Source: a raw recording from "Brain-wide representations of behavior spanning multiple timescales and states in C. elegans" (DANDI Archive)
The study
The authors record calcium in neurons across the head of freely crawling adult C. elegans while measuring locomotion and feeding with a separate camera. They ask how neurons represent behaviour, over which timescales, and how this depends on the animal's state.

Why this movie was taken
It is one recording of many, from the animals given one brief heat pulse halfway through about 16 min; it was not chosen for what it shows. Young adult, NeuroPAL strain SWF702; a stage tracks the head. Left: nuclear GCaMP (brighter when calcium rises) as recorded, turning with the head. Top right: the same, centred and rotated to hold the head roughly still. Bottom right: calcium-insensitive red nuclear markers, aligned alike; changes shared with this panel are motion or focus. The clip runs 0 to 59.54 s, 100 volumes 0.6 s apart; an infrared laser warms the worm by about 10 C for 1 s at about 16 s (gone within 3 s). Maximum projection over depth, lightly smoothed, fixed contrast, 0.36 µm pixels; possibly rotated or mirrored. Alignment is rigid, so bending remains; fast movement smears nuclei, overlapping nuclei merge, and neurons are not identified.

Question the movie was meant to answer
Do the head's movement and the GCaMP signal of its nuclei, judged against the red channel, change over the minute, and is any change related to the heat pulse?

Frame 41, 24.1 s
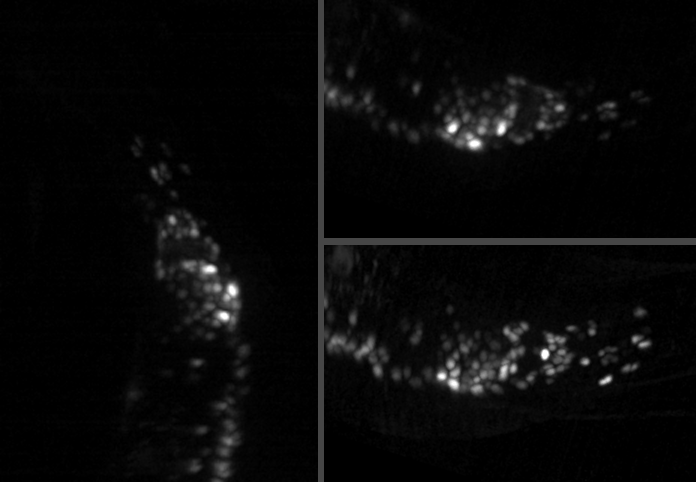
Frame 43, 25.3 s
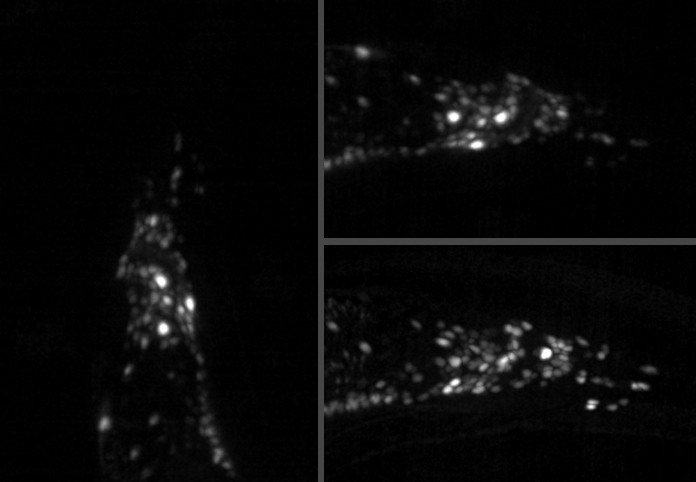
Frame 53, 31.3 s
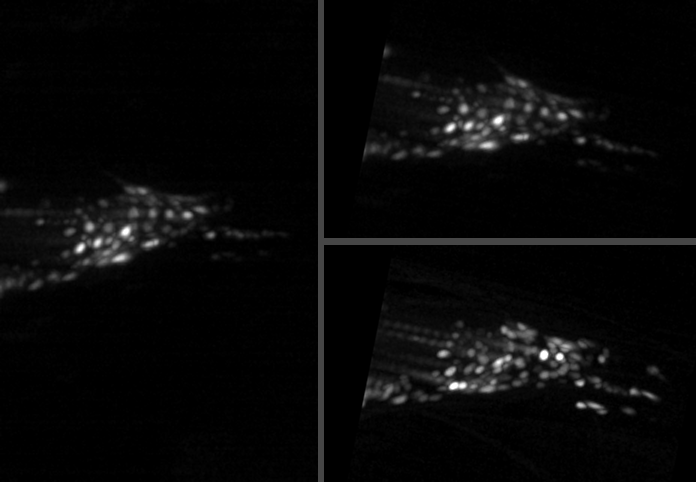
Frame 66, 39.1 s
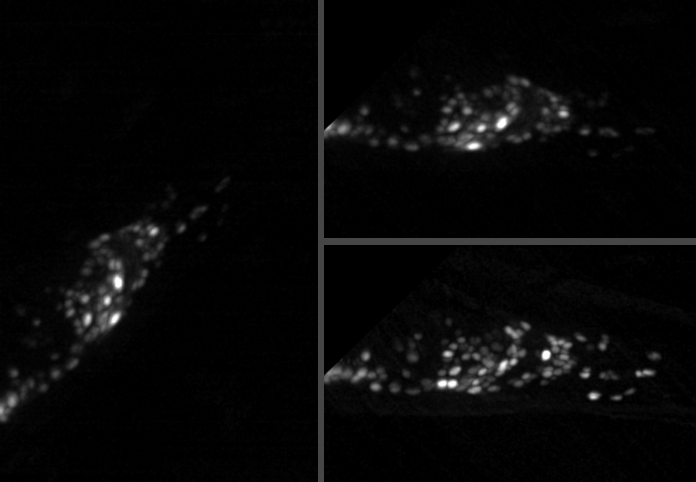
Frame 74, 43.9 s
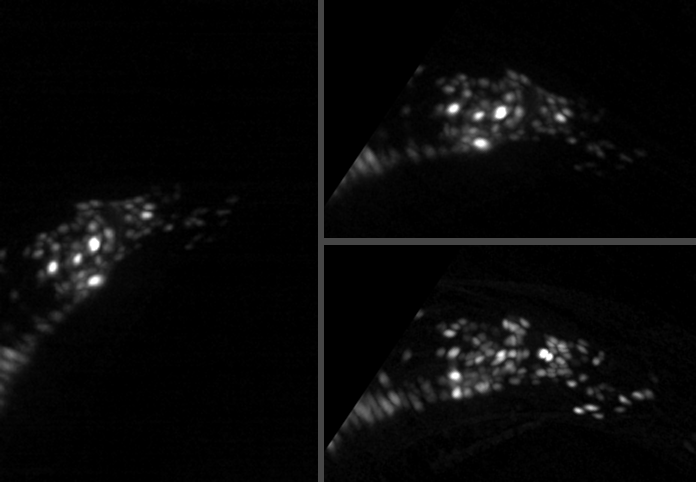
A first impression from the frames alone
A shared group switches on about 3 s into long reversals, whether heat-timed or not, and not clearly in a 3.6 s one. Seen: the nuclei brighten from about 19.8 s (backing logged from 16.8 s) and again by 38.5-39.1 s (backing from 35.5 s). They stay bright through opposite neck bends and fade after each bout, without a matching red rise. In the 53.5-57.1 s reversal there is no clear group return. Known: command and reversal-associated neurons such as AVA, AVE, RIM and AIB are active in backing. Inference: the group may report commitment to sustained backing, because movement begins well before the visible nuclear rise. Slow nuclear calcium could produce the same lag.

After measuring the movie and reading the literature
Backing-related neurons ramp up during worm reversals
During two long backward crawls, a few of this worm's neurons brightened gradually over several seconds, while in one shorter backward crawl one of three measured cells brightened and two did not, so the group does not act as one 'commitment' switch.

Two tests the claim needs could not be run: identifying the cells, and sorting all reversals of the 16 min recording by duration. Two tests went partly against the simple account: a sensor-lag model failed for one nucleus, and reversal correlation did not beat chance in two of five other movies.

Worms back up under the control of interneurons whose calcium rises in reversals. The first reader saw a group of nuclei light up about 3 s into two long reversals, not in a shorter one, and suggested a commitment signal.

The brightening is real. With volumes registered on the red channel, nuclei A, C and D rise in 2 of 2 long reversals, one after the heat pulse and one later; B also rises but is poorly tracked. Red does not rise with them, and the result survives without the non-rigid step. The delay to a clear rise is also real: 1.8 to 4.2 s by a baseline threshold. But this is a ramp and not a switch: C climbs steadily from 322 to 1115 over about 4 s. When the ramp begins is unsafe, because the frame at onset is smeared and partly out of field.

The 'shared group' fails. In the one 3.6 s reversal, D rises from 612 to 1030 and falls again, while A and C do not, though C had gained 321 and 461 by that time in the long bouts. A leaky filter fitted to earlier bouts predicted a rise in C that did not come, so sensor lag alone does not explain its silence. This is one event, 5.4 s after another reversal, with A near the display ceiling.

Across six movies, 20 of 28 nucleus-bouts of 7 s or more crossed threshold, at 1.8 to 8.4 s (median 4.2 s), so there is no fixed 3 s. Reversals of 1.8 s or less gave 0 of 5. The two complete, isolated 3.6 s bouts gave 1 of 3 here and 2 of 3 in rec_16049392. Fewer responses in short bouts fit a slow ramp as well as a duration code. Maximum projection can merge neighbouring nuclei, and a one-minute excerpt holds few bouts.

Reversal-linked transients, ramps, and cells active in some reversals but not others are in print (PMC8439659; PMC7338056). The source paper could not be opened.

I conclude that these are ordinary backing-associated neurons with slow, cell-specific ramps (about 80%); their identity and the cause of the lag are inferred. A commitment signal is not supported, nor excluded (about 10%).

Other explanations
1) Commitment or duration signal in sustained backing: about 10%. For: A and C silent in the 3.6 s bout; 0 of 5 nucleus-bouts respond in bouts <=1.8 s; the long-only filter fits C better; lags of seconds are common. Against: D rises in that bout, and 2 of 3 nuclei rise in the 3.6 s bout of rec_16049392, one of them only at its end; any slow ramp gives less signal in short bouts; one event in this worm.
2) History or near-ceiling baseline (bout 3 starts 5.4 s after bout 2, A at about 1200 of 1283) explains A's silence: likely for A; less so for C, which started near 700, as in bout 2. Sub-question of the main explanation.
3) Another feature of the bout (following turn, speed): untested. 3 s speed means are similar (-0.08 versus about -0.09 to -0.12 mm/s).
4) Motion, focus, bleaching or display: under 5%. Red does not rise and some nuclei fall at the same time (202,80: 717>287). Overlap in the maximum projection could merge cells, so each 'nucleus' may be more than one; clipping hides plateau sizes.
5) Heat-evoked response: under 5% for the group; it recurs at 35.5 s without heat. Note that the two other heated movies did not pass the chance test.

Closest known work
PMC8439659 (Hallinen 2021, passages opened), nearest: identified AVA in moving population recordings, transients begin at backward onset and peak near its end, in nearly all large reversals; other neurons contribute to some reversals but not others. Same: reversal-linked, slow, instance-selective cells. Differs: AVA identified, no heat pulse. Left as new: nothing established; only one event in which A and C skip a 3.6 s bout while D joins.
PMC7338056 (Wang 2020, passages opened): AVA, AVE, AIB, RIM rise in backing; AIB ramps, with slope depending on whether a turn follows; reversals under 1.5 s may have negative slope.
PMC5965667 (Bhardwaj 2018, passages opened): AVA calcium higher and longer in mutants with longer reversals.
PMC7014571 (Kaplan 2020, passages opened): reversal command scored as AVA rise plus high phase.
PMC3970007 (Shipley 2014, passages opened): AVA recording in moving worms.
PMC13277833 (passages opened): aversive-state integrators; a different result.
PMC5142811 (abstract only): pan-neuronal thermal screen.

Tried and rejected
Nucleus B timing (tracking jumps to a dim neighbour). Exponential onset fits for A in bouts 2-3 (ceiling) and the filter fit to D (training rms 176-177, bounds). Latency in rec_16049371 at 16.9 s (baseline too variable: thresholds above ceiling); its gradual medians are therefore not used for timing. rec_16049389 bout at 50.5 s (no baseline). My first claim that three other worms show rises in short reversals: withdrawn, because only one of these bouts (rec_16049392) is both complete and isolated. Nuclei could not be matched between worms.

